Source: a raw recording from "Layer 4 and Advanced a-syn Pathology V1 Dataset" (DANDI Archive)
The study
Alpha-synuclein preformed fibrils, which seed Lewy-like aggregates, were injected into mouse primary visual cortex (V1). Neuronal calcium was then imaged in vivo, in layer 4 at 3-6 months and in another mouse line at 11-13 months.

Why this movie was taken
It is one of many runs collected to follow neuronal activity after injection; nobody chose it for what it shows. It is a spontaneous activity run from live Scnn1a-Cre:GCaMP8s mouse 1303, 6 months after injection; the file does not say whether fibrils or control were given. Two-photon imaging of one plane shows GCaMP8s, targeted mainly to layer 4 excitatory neurons, which brightens when they fire and does not label aggregates. Left: fluorescence, fixed contrast. Right: same field, dF/F above each pixel's 30th percentile in this clip, black 0% to white +142%; fine speckle is noise and embossed edges are tissue motion. The excerpt runs 0-59.6 s (150 frames, 0.4 s apart, each averaging 4 raw frames at 10 Hz), from raw frames 2024-2623 of 3000. Averaging blurs fast events. Frames were rigidly aligned, downsized and smoothed; bleaching was not corrected. No scale is recorded; the view may be rotated or mirrored.

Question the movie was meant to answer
What spontaneous calcium activity, if any, do the labelled V1 neurons show, and how is it distributed across cells and time?

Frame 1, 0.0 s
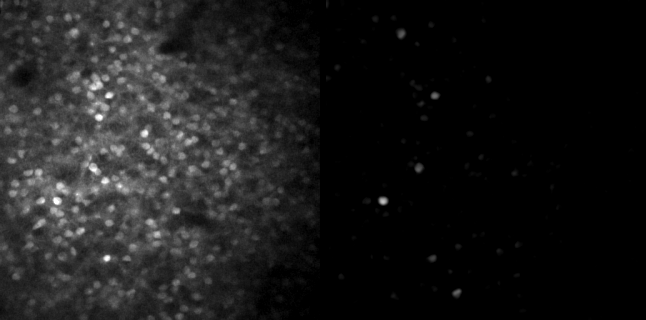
This is a sheet of excitatory neurons in mouse V1, mostly layer 4 cells, whose small round somata sit closely packed in a haze of labelled dendrites and axons. The unlabelled dark gaps are probably blood vessels. Layer 4 cells normally receive visual drive from the thalamus, excite one another locally and pass the signal to layer 2/3, while inhibitory neurons, not labelled here, keep firing sparse. When a cell spikes, calcium enters through voltage-gated channels and binds GCaMP8s; the signal then fades as calcium is pumped out, so a bright soma reports recent firing rather than single spikes. The run asks which cells fire without a set stimulus, and whether they do so alone or together. Alpha-synuclein aggregates could alter that balance, but they are invisible here and this mouse's treatment is unknown.

At this moment activity is sparse. About half a dozen scattered somata stand clearly above their own baselines, one most strongly, with a few dozen weakly raised. Most cells and the surrounding neuropil stay near baseline, which argues against a population-wide burst. Some somata look bright in raw fluorescence yet show little dF/F, so they probably hold more indicator or a higher resting calcium rather than being newly active.

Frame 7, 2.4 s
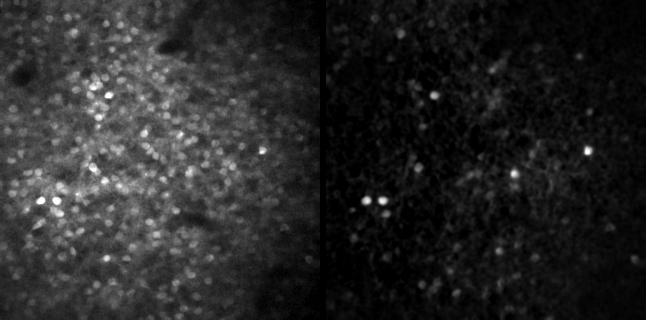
The network stays sparse, but the set of active neurons is growing. Three somata join at staggered times: the neighbour of the strongest cell and a cell far across the field both climb within about 0.8 s, while a third, between them and the far edge, rises gradually over about 2 s and is brightest at 2.4 s. Most cells that began raised stay up or brighten further, and only one or two fade. The strongest stays high throughout. Since GCaMP8s typically decays within a second after brief firing, these plateaus probably reflect repeated spikes rather than one slowly fading event. The gradual riser probably accumulates calcium over successive spikes.

Faint, patchy signal also appears in the neuropil around the central cells, probably from activity in many dendrites and axons, although tissue motion contributes to the texture. The scattered positions and unequal onsets still argue against a shared burst. The adjacent active pair could share input or excite one another, but one overlap cannot separate this from chance.

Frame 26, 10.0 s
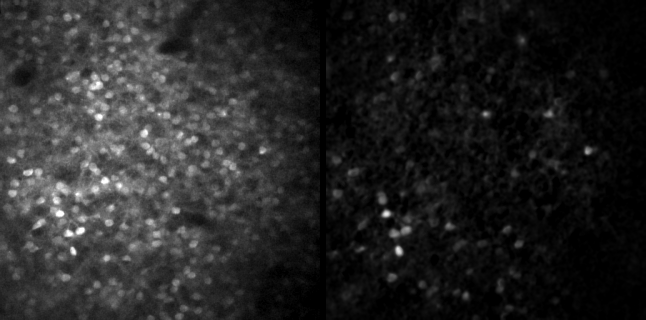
The active set grows, then drops back and turns over. From 3.6 s several somata join toward the near and lower edges, and at 5.2 s activity and neuropil both reach their highest level so far. Within 0.8 s most active cells and the diffuse signal fall together, while the tissue stays as sharp as before, so loss of focus does not explain it. The adjacent pair, on a plateau until about 4.8 s, drops sharply by 6.4 s; one member is near baseline by 7.6 s and the other stays weakly raised. The shared fall suggests that common drive is withdrawn, perhaps with cortical state.

The neighbour just below the pair, only faintly raised before, is brightest of the group by 7.6 s, and at 8.8-10.0 s several somata nearby rise. Shared input or recurrent excitation could explain this, but one sequence cannot exclude chance. The far-edge cell dims but remains active, the gradual riser fades slowly, and two separate cells higher in the field are raised by 10.0 s.

Neuropil is low through most of 6.0-8.0 s, apart from a brief return at 6.8 s, and has recovered by 10.0 s. The vessel lumens, which hold no labelled cells, dim almost as much, so much of this signal is haze from processes above and below the plane.

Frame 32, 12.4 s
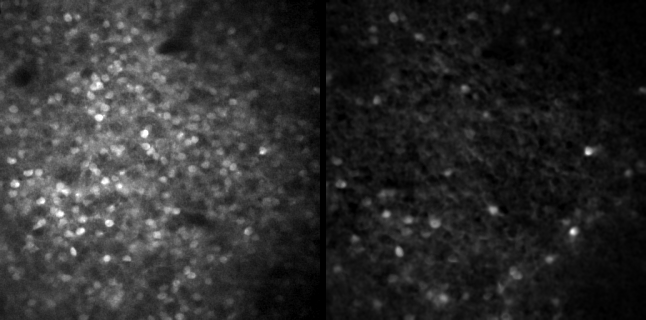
The local group near the original pair dims as a scattered set of neurons across the field becomes active. The group's two brightest members fade by about a third and stay moderately raised, and the two separate cells higher in the field also decline. From 11.6 s, a soma beside the group, one far across the field and a third between them all rise; the far cell is among the brightest by 12.0 s, while the third climbs more slowly. The long-active far-edge cell dims until about 11.2 s, then rebounds, probably from renewed spiking. In little over a second the number of clearly active somata more than doubles, so these onsets begin to look like shared recruitment rather than independent events.

Neuropil dips at 10.4-10.8 s, then rises across the whole field to its highest level so far at 12.4 s, alongside these new cells. That fits a rising shared cortical drive. However, embossed texture from 11.2 s and a changed vessel outline indicate tissue movement, possibly in depth, so some cells may have entered the plane rather than changed firing. The far cell, barely visible in raw fluorescence before, is therefore ambiguous.

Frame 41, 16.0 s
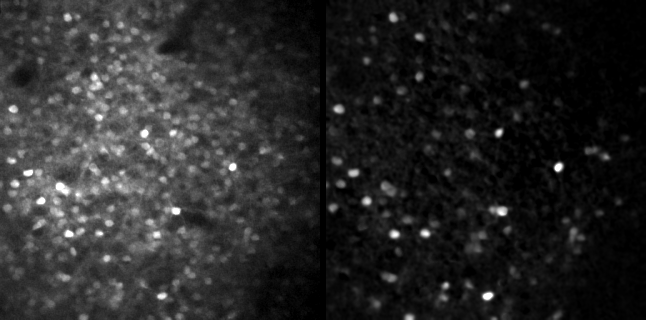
The network enters its most active phase so far through a broad, field-wide recruitment. About twice as many somata are clearly active at 13.6 s as at 12.4 s, and the number peaks near 15.6 s. So many overlapping onsets would be unlikely if the cells fired independently, so a shared drive probably rises. Within it the cells keep their own timing: two close neighbours in the original local region reach high levels about 0.4-0.8 s apart and stay high, probably through repeated spiking, while a cell toward the far side climbs from about 12.8 s to a strong plateau at 15.2-16.0 s. Near the central vessel, the soma that rose by 12.4 s fades slowly while its immediate neighbour becomes bright by 16.0 s. The earlier far-edge cell and the far soma that rose at 12.0 s decline.

Neuropil rises with this recruitment and peaks at 13.6 s. By 16.0 s it has fallen by about half, yet about as many somata are active, so cells outlast the diffuse peak. Perhaps firing persists locally once common input eases. Motion recurs at 12.8 and 14.4 s, but many bright cells persist through the steadier frames, supporting real firing.

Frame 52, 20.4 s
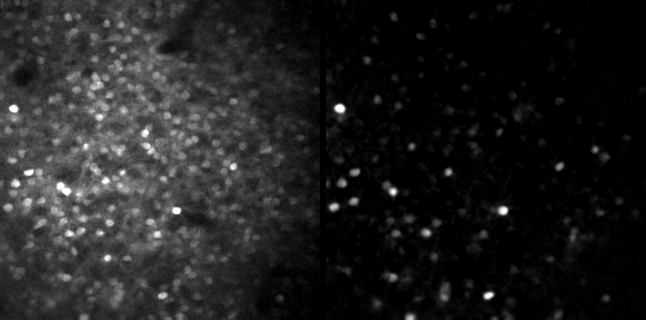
The active phase surges once more and then thins into a smaller set of sustained neurons. At 16.8-17.6 s two separate somata, one at the near edge and one near the lower edge, peak together and then decline, while dozens of others remain raised; by 20.4 s roughly a third of the cells active at 16.8 s have dropped out. The soma by the central vessel stays bright throughout, and the one higher along the near edge brightens further, so both are probably still spiking repeatedly. In contrast, a strongly active central cell fades over about two to three seconds and the far-side peak cell over about three, slower than GCaMP8s usually clears after brief firing, which suggests tapering spiking. The two close neighbours in the local region also decline, one more than the other.

Nearby, a soma that was bright at 16.0 s drops by 16.8 s, and a different cell beside it rises by 19.6 s. Another soma climbs to a peak at 19.6-20.0 s, as does the lower member of a touching pair. These separate timings show individual cells leaving and joining within a shared, waning phase.

Neuropil fluctuates, then is darkest at 20.4 s with several somata still active; changing embossed texture means movement may contribute.

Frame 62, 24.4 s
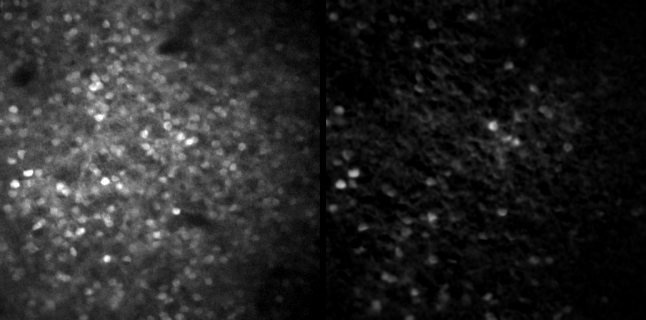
The sustained active set shuts down together while new local groups take over. A brief field-wide rise at 21.6 s lifts several of these cells, including a central soma and a near-edge one that peak sharply then. Between 21.6 and 22.8 s nearly all of them fall at once: the soma by the central vessel, the lower member of the touching pair, the bottom-edge cell and others lose about half or more of their signal, and the long-active near-edge cell follows over the next seconds. Such a shared fall in about a second suggests that common excitatory drive is withdrawn, perhaps with a change in cortical state, rather than each cell tapering alone.

Somata and neuropil dim together at 22.4-22.8 s without any loss of sharpness. Neuropil returns by 23.2 s but most old cells do not recover, so their decline is probably real. By then two near neighbours beside the original local region stand out and stay high, one jumping within 0.4 s, while an elongated soma nearby brightens and fades by 24.4 s. From 23.6 s a small cluster between the two vessels becomes active with the neuropil around it, consistent with shared input or recurrent excitation. Tissue movement at 24.4 s makes the latest neuropil rise and small somatic changes uncertain.

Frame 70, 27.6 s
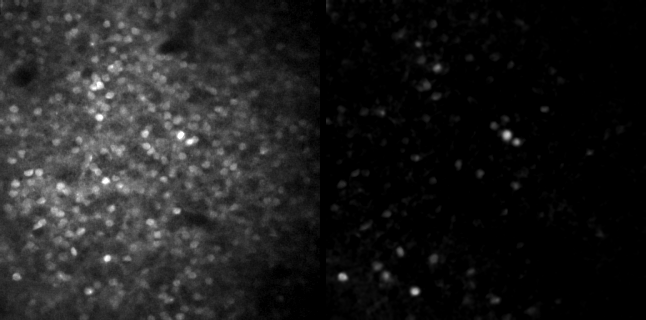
Activity passes between neighbours inside the cluster between the two vessels rather than spreading outward. The cell leading at 24.4-24.8 s fades from 25.2 s, while an adjacent soma climbs from 25.6 s, becomes the brightest neuron in the field by 26.4 s and holds to 27.2 s, probably through repeated spiking, before dimming at 27.6 s; a third member is active throughout and peaks at 26.8 s. This staggered overlap fits shared input reaching cells at different strengths, or local excitation. A single cell driving the next is less likely, since in layer 2/3 of mouse V1 firing one pyramidal cell reliably recruits under 1% of its neighbours (PMC5911487).

The two near neighbours beside the original local region decline together from 25.2 s and are almost at baseline by 27.6 s, so they may share input. Near the lower edge, one soma is active from about 24 s onward and an elongated one persists nearby. Several others stand out there only at 27.6 s, one strongly.

Neuropil falls after 24.8 s, partly recovers by 26.8 s and is very low at 27.6 s while these somata remain bright. Tissue movement at 24.8, 26.4 and 27.2 s leaves a focus change possible, so the latest arrivals are provisional.

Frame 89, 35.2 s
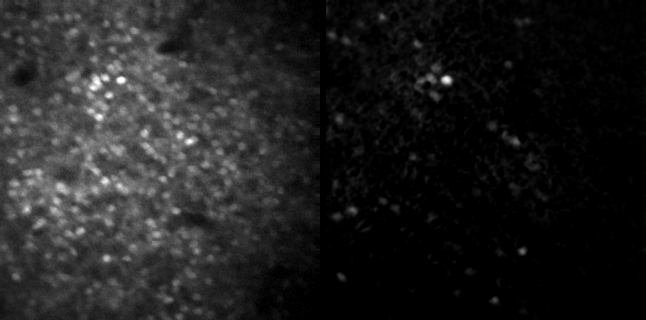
The network falls to its quietest so far, then re-forms around one tight local group between the round vessel and the upper elongated one. By 28.8-29.2 s most somata and the neuropil are near baseline, and the cluster between the two elongated vessels is fading. One soma in the new group is up by 29.6-30.0 s, is the field's strongest by 30.4 s and holds past 34.0 s, so it is probably spiking repeatedly. Its neighbours rise less and later, one peaking at 33.2-34.0 s. Shared input or local excitation could explain this.

Toward the near edge, two other somata peak in turn, one at 32.8 s and the other at 34.0 s. The first is the strongest cell of the opening seconds, and a neighbour in the new group was also active then, so these cells fire in repeated bouts separated by more than 20 s of silence. Of the provisional lower-edge arrivals, one stays active for several seconds, supporting real firing, while others fade.

Neuropil rises at 31.2 s, falls by 32.0-32.8 s and returns at 34.0 s while the leading soma stays high, so its firing does not simply follow the diffuse signal. From 34.4 s most other active somata fall, but the tissue blurs at 34.8-35.2 s, leaving that dimming uncertain.

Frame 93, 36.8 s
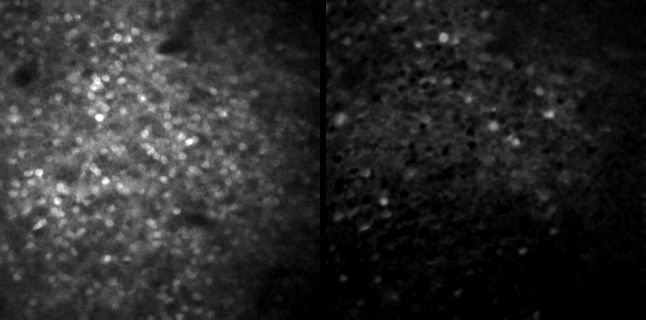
The local group between the round and upper elongated vessels shuts down, leaving the soma layer almost silent before scattered neurons elsewhere take over. Its brightest remaining soma fades stepwise over about 1.6 s and its neighbours stay weak, so the dimming left uncertain at 35.2 s was probably real there. That slow fall suggests spiking tapers rather than stops at once. By 36.0-36.4 s only a handful of cells remain active.

Recruitment is staggered: the strongest cell of the opening seconds, which had dimmed, rebounds to a peak at 36.0 s and partly holds, one at the near edge is bright by 36.0 s and persists, and a central soma builds to its highest level at 36.8 s. By then one cell beside the upper elongated vessel and another across the field have jumped within 0.4 s, suggesting fresh spike bursts.

Neuropil rises sharply at 36.8 s, but mainly in the half of the field around the round and upper vessels, with little in the lower field, while many cell bodies remain dark holes within it. A regional rise argues against simple field-wide brightening and probably reflects dendrites and axons that are active while most of these somata fire little. Calcium cannot show whether those cells are depolarised below threshold. Blur and embossing make the newest arrivals provisional.

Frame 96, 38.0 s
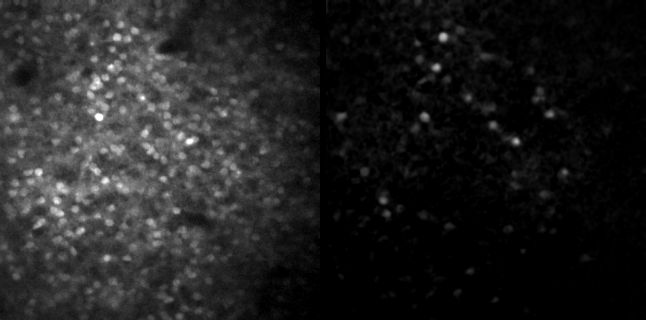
The network stays scattered, and a few more neurons join as diffuse neuropil activity drains away. The soma beside the upper elongated vessel strengthens to 37.6 s and stays bright, while a small neighbour peaks at 37.2 s and fades, closer to a brief burst. By 37.6 s two other somata have risen sharply, one near that vessel and one deeper in the dense region, and both hold to 38.0 s. Their near-simultaneous rise could reflect shared input, but one coincidence cannot show it.

The chain toward the centre is uneven: the central soma dims by 38.0 s while its nearby partner stays high. The cell across the field peaks at 37.2 s, then declines.

Neuropil collapses between 37.2 and 38.0 s with these somata still active, so at least those two earlier arrivals were probably really firing. Blur at 37.2 s, gone by 38.0 s, may have exaggerated the dark cell bodies seen within the neuropil.

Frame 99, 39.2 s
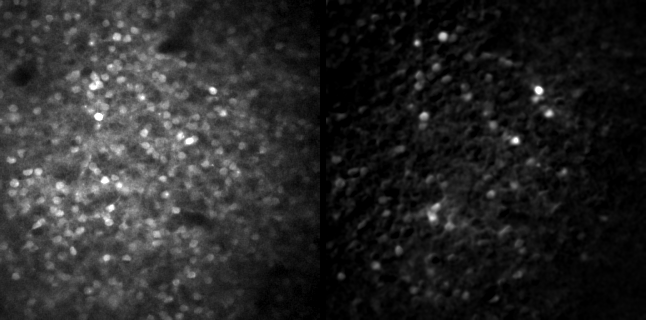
Activity now concentrates in two separate places while the sustained neurons keep firing. On the sparsely labelled far side, one soma jumps within 0.4 s, becomes the field's strongest by 38.8 s and holds. A close neighbour, already active, climbs more gradually, while the soma touching the leader rises only to about half the leader's level, part of which may be light spilling over from it. A fast onset followed by a plateau suggests a spike burst and then continued firing. The unequal neighbours suggest that any shared drive reaches them at different strengths.

In the dense region across from the lower elongated vessel, a tight group builds from faint at 38.4 s to bright at 39.2 s, with hazy neuropil around it. This could reflect local excitation or common input, but tissue movement at 39.2 s makes its final level provisional.

The central partner and the soma beside the upper vessel persist, probably still spiking. The soma that rose near that vessel by 37.6 s tapers, so the two cells that rose together then do not stay coupled.

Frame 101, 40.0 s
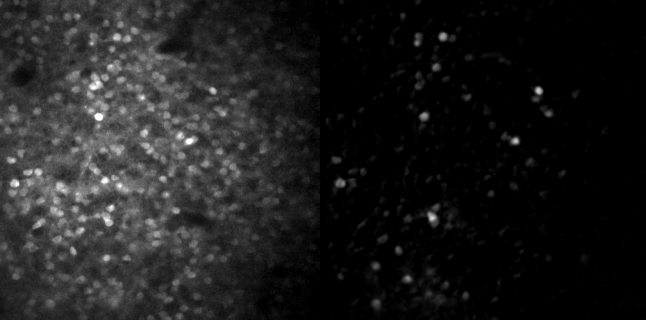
Diffuse activity drains away again, leaving a small set of firing neurons on a quiet background. Neuropil falls modestly by 39.6 s and nearly vanishes by 40.0 s. The far-side leader, the central partner and the soma beside the upper vessel all stay well above baseline, so they are probably still spiking. The leader's close neighbour fades steadily, so the two do not share one time course.

The tight dense-region group narrows. One soma remains bright at 40.0 s in the steadier image, supporting real firing there, while the cell touching it and the surrounding haze weaken.

Recruitment continues as the background falls: a soma at the near edge climbs over 0.8 s, and two near the lower edge stand out by 40.0 s beside a patch of raised neuropil. That patch is visible from 39.6 s and could mark a new local focus of shared input. Because these cells brighten against a field-wide drop, simple dimming cannot explain them, though a small focus shift could contribute to both.

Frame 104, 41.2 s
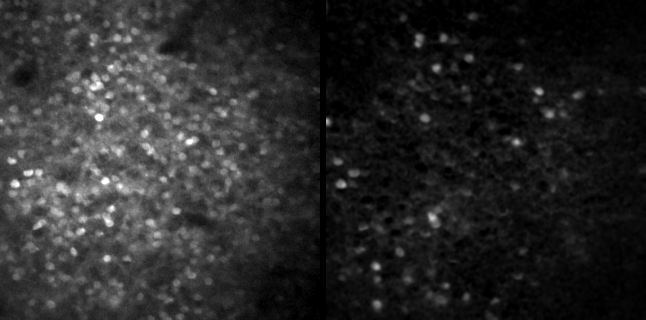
Diffuse activity returns across the field, and somatic activity recovers with it. Neuropil rises from nearly absent at 40.0 s in each following frame, and the number of clearly active somata climbs from about a dozen to about twenty. Most cell bodies still stay dark within the haze, so the returning input drives only a minority of layer 4 cells to fire detectably. Embossed texture by 41.2 s means movement could exaggerate that contrast.

The established cells respond unequally. The dense-region soma stays bright and the near-edge soma brightens, probably through continued spiking, whereas the far-side leader, central partner and soma beside the upper vessel dim. The leader's close neighbour stops fading and brightens, so its drive may be renewed.

Additions are scattered: a far-side soma and one near the upper vessel climb by 41.2 s, as does a neighbour of the near-edge cell. Near the lower edge two somata brighten clearly and hold, while the raised patch there no longer stands out from the surrounding neuropil, so it looks more like part of a wider return of activity than a separate local focus.

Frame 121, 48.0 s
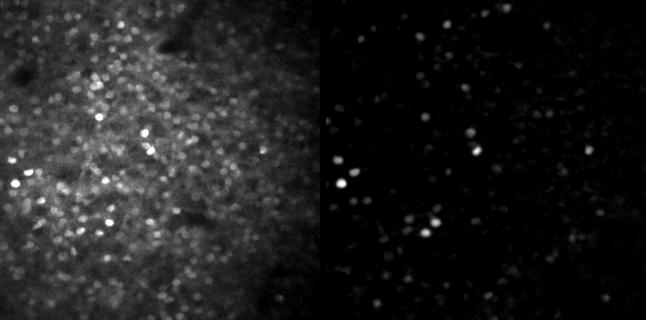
A second, smaller active phase builds, concentrated in three local groups whose leading members peak at about the same time. In the near-edge trio, one soma is brightest at 43.6 s; by 45.6 s it has dimmed while its two neighbours surge, and only one of these stays very bright at 48.0 s. In the dense-region group, one of two touching somata takes over by 44.8 s and peaks at 46.4 s, a neighbour peaks briefly at 44.4 s, and another builds from 42.4 s and is strong from 45.6 s. A central soma, weak at 44.8 s, peaks by 46.4-46.8 s and stays high, while its close partner rises more slowly. One isolated far-side soma, active from 44.4 s, also peaks at 46.0 s. Peaks within about 1.5 s in separate places suggest a drive shared across the field, with cells inside each group following it at their own pace.

Several leaders were also active in the earlier phase around 13-22 s, so individual neurons join repeated bouts. The earlier far-side group fades.

Neuropil persists to 47.6 s, with movement at 42.4 and 44.8 s, then nearly vanishes at 48.0 s as many somata dim too. Since leading cells in all three groups outlast it in a sharp frame, their firing is unlikely to be a motion or neuropil artefact.

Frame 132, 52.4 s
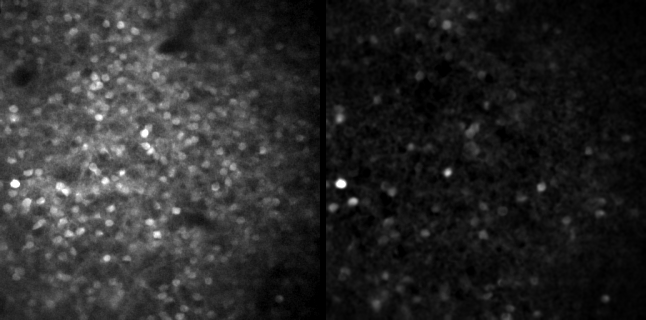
The network drops to one of its quietest states so far, with most groups losing drive together. The dense-region touching pair, the central pair, two members of the near-edge trio and the isolated far-side soma all fade from 48.0 to about 50.4 s. This shared decline suggests that common excitatory drive falls, perhaps with cortical state, and its slow course fits tapering spiking.

A few neurons escape it. The near-edge leader dips at 49.6 s, then recovers and stays very bright, while a different neighbour strengthens by 49.2-50.0 s and another joins by 51.2 s. Between the central and dense-region groups, one soma climbs from 48.8 s and remains active. Firing against a nearly dark but sharp background at 49.6-50.8 s argues against a loss of focus as the explanation, and suggests local or cell-specific drive.

Neuropil returns broadly at 52.4 s with only modest somatic recruitment. The tissue has visibly shifted, so that rise and a newly bright far-side soma remain provisional.

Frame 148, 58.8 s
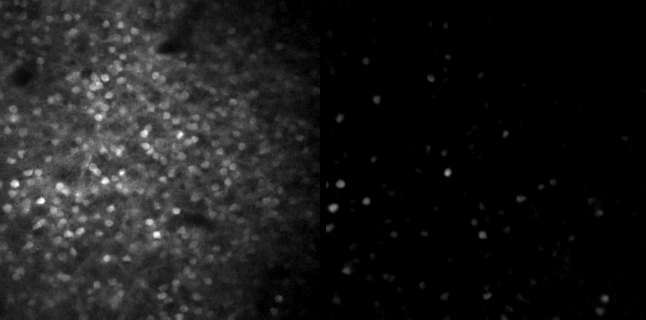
The network has a brief recovery and then subsides again, while the near-edge group loses its dominant neuron. At 54.4-54.8 s several somata near that edge and across the lower field brighten within about 0.4 s as neuropil returns, and clearly active cells reach about twenty, almost three times the number at 52.0 s. Such near-simultaneous onsets suggest a short rise in shared drive.

The leader, very bright since before 50 s, dims from about 55 s but stays active, so its spiking probably tapers. One neighbour brightens by 54.4 s and is still raised at 58.8 s. Another peaks at 54.4 s and is weak by 55.6 s, just as the soma beside it rises; that cell is bright by 56.4 s. This handover fits shared local drive reaching cells at different times, without showing that one cell drove the next.

The soma between the central and dense-region groups is strong to 54.4 s, then weakens but remains active, as does one near the lower elongated vessel. The provisional far-side soma is brighter at 54.4-54.8 s, favouring real firing, before fading.

Neuropil is patchy at 53.6 s amid movement, returns at 54.4 s, then fluctuates and is almost absent at 58.8 s. Raw haze also falls then, so a focus shift may exaggerate that last drop, yet scattered somata still stand out.

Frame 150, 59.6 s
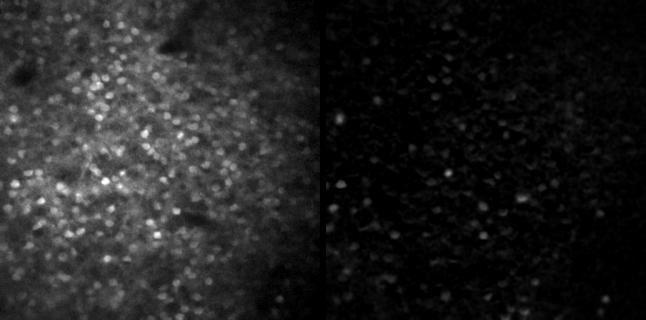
Firing subsides further as the clip ends, and no new population event replaces it. Two of the brighter near-edge neurons dim over 0.8 s, while the central soma between the central and dense-region groups dips and then returns to its level. Graded falls fit calcium being cleared as spiking slows. Another near-edge soma rises slightly, and one near the lower elongated vessel doubles, so the decline is not uniform. Embossed texture by 59.6 s shows movement, which makes those small rises and the faint neuropil return provisional.

Over the minute, the labelled neurons show patchy spontaneous activity whose level swings widely: a large active phase around 13-22 s, a smaller one around 42-48 s and near-silence around 29 and 36 s. Individual cells plateau for seconds, and the active set keeps changing. Diffuse neuropil tends to rise and fall with the number of active somata, although single cells often outlast it. A shared, state-like drive plus local input probably shapes this pattern, but the clip cannot identify its source, nor link anything here to alpha-synuclein without knowing this mouse's treatment.

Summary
Layer 4 excitatory neurons in V1 normally combine thalamic input with local excitation, while unlabelled inhibitory cells keep firing sparse. Spikes admit calcium, which brightens GCaMP8s. Throughout this minute a minority of neurons was active against mostly quiet neighbours, but the size of that minority swung widely. About half a dozen somata stood out at 0 s; more joined by 5.2 s, then most fell together at 6.0 s. The largest phase followed: among 129 somata that were active at some time, clearly raised cells went from 17 at 12.4 s to 34 at 13.6 s and 41 at 15.6 s. It thinned, then the remaining cells shut down together at 21.6-22.8 s. Local groups followed between the two elongated vessels (23.6-28.8 s) and between the round and upper elongated vessels (30-36 s), separated by near-silence around 29 and 36 s. A smaller phase peaked in three places at 45.6-47.2 s and faded by about 50.4 s, although a near-edge neuron stayed bright until about 55 s. After a brief recovery at 54.8 s, few cells remained strongly active at 59.6 s. Multi-second plateaus probably reflect repeated spiking.

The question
The movie answers this partly. It shows spontaneous activity that is sparse at any moment, spread over the field, and grouped in time. Onsets were staggered over a second or two rather than synchronous, as at 12.4-15.6 s, but more cells were active together than the same traces give when shifted independently in time (41 against at most about 29). Shared fluctuations of this kind also appear in another run of this mouse and in another mouse of unknown treatment, so they are not peculiar to this clip. Neighbours were only slightly more alike in time than distant cells, no more than chance allows here. Spike counts, exact synchrony and event rates cannot be read from averaged frames, and movement leaves some cells doubtful. With one plane, one minute and unknown treatment, nothing here bears on alpha-synuclein.

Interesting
Many neurons rose and fell together, most clearly at 12-14 s and 21.6-22.8 s. The second fall came without any blur, so loss of focus does not explain it. A change in cortical state, such as arousal or running, may raise and withdraw common drive; locomotion alters some layer 4 excitatory cells in mouse V1 (PMC5030095). Confidence in the joint changes is good, in their cause low. Recording pupil and running alongside would test it.

Some somata stayed bright for many seconds, including a near-edge neuron through the quiet period around 50 s. They may receive persistent drive or be unusually excitable. Sustained signal is fairly certain; sustained spiking is only probable. Cell-attached recording during imaging would test it.

Neuropil tended to rise and fall with the number of active somata (correlation about 0.7), yet nearly vanished at 40.0 and 48.0 s while some cells stayed bright. Diffuse signal probably sums the input and output of many cells, and in layer 2/3 it is known to be coherent over at least 200 µm (PMC5519560). But vessel lumens changed almost as much, so much of it is haze from outside the plane, and imperfect removal of that haze could inflate the link. A soma-restricted indicator would separate the two.

Neighbours sometimes handed over activity, as at 24.4-27.6 s and 54.4-56.8 s. Opposed time courses were no commoner among close cells than distant ones, so these may be chance; the full run would give a fairer test.

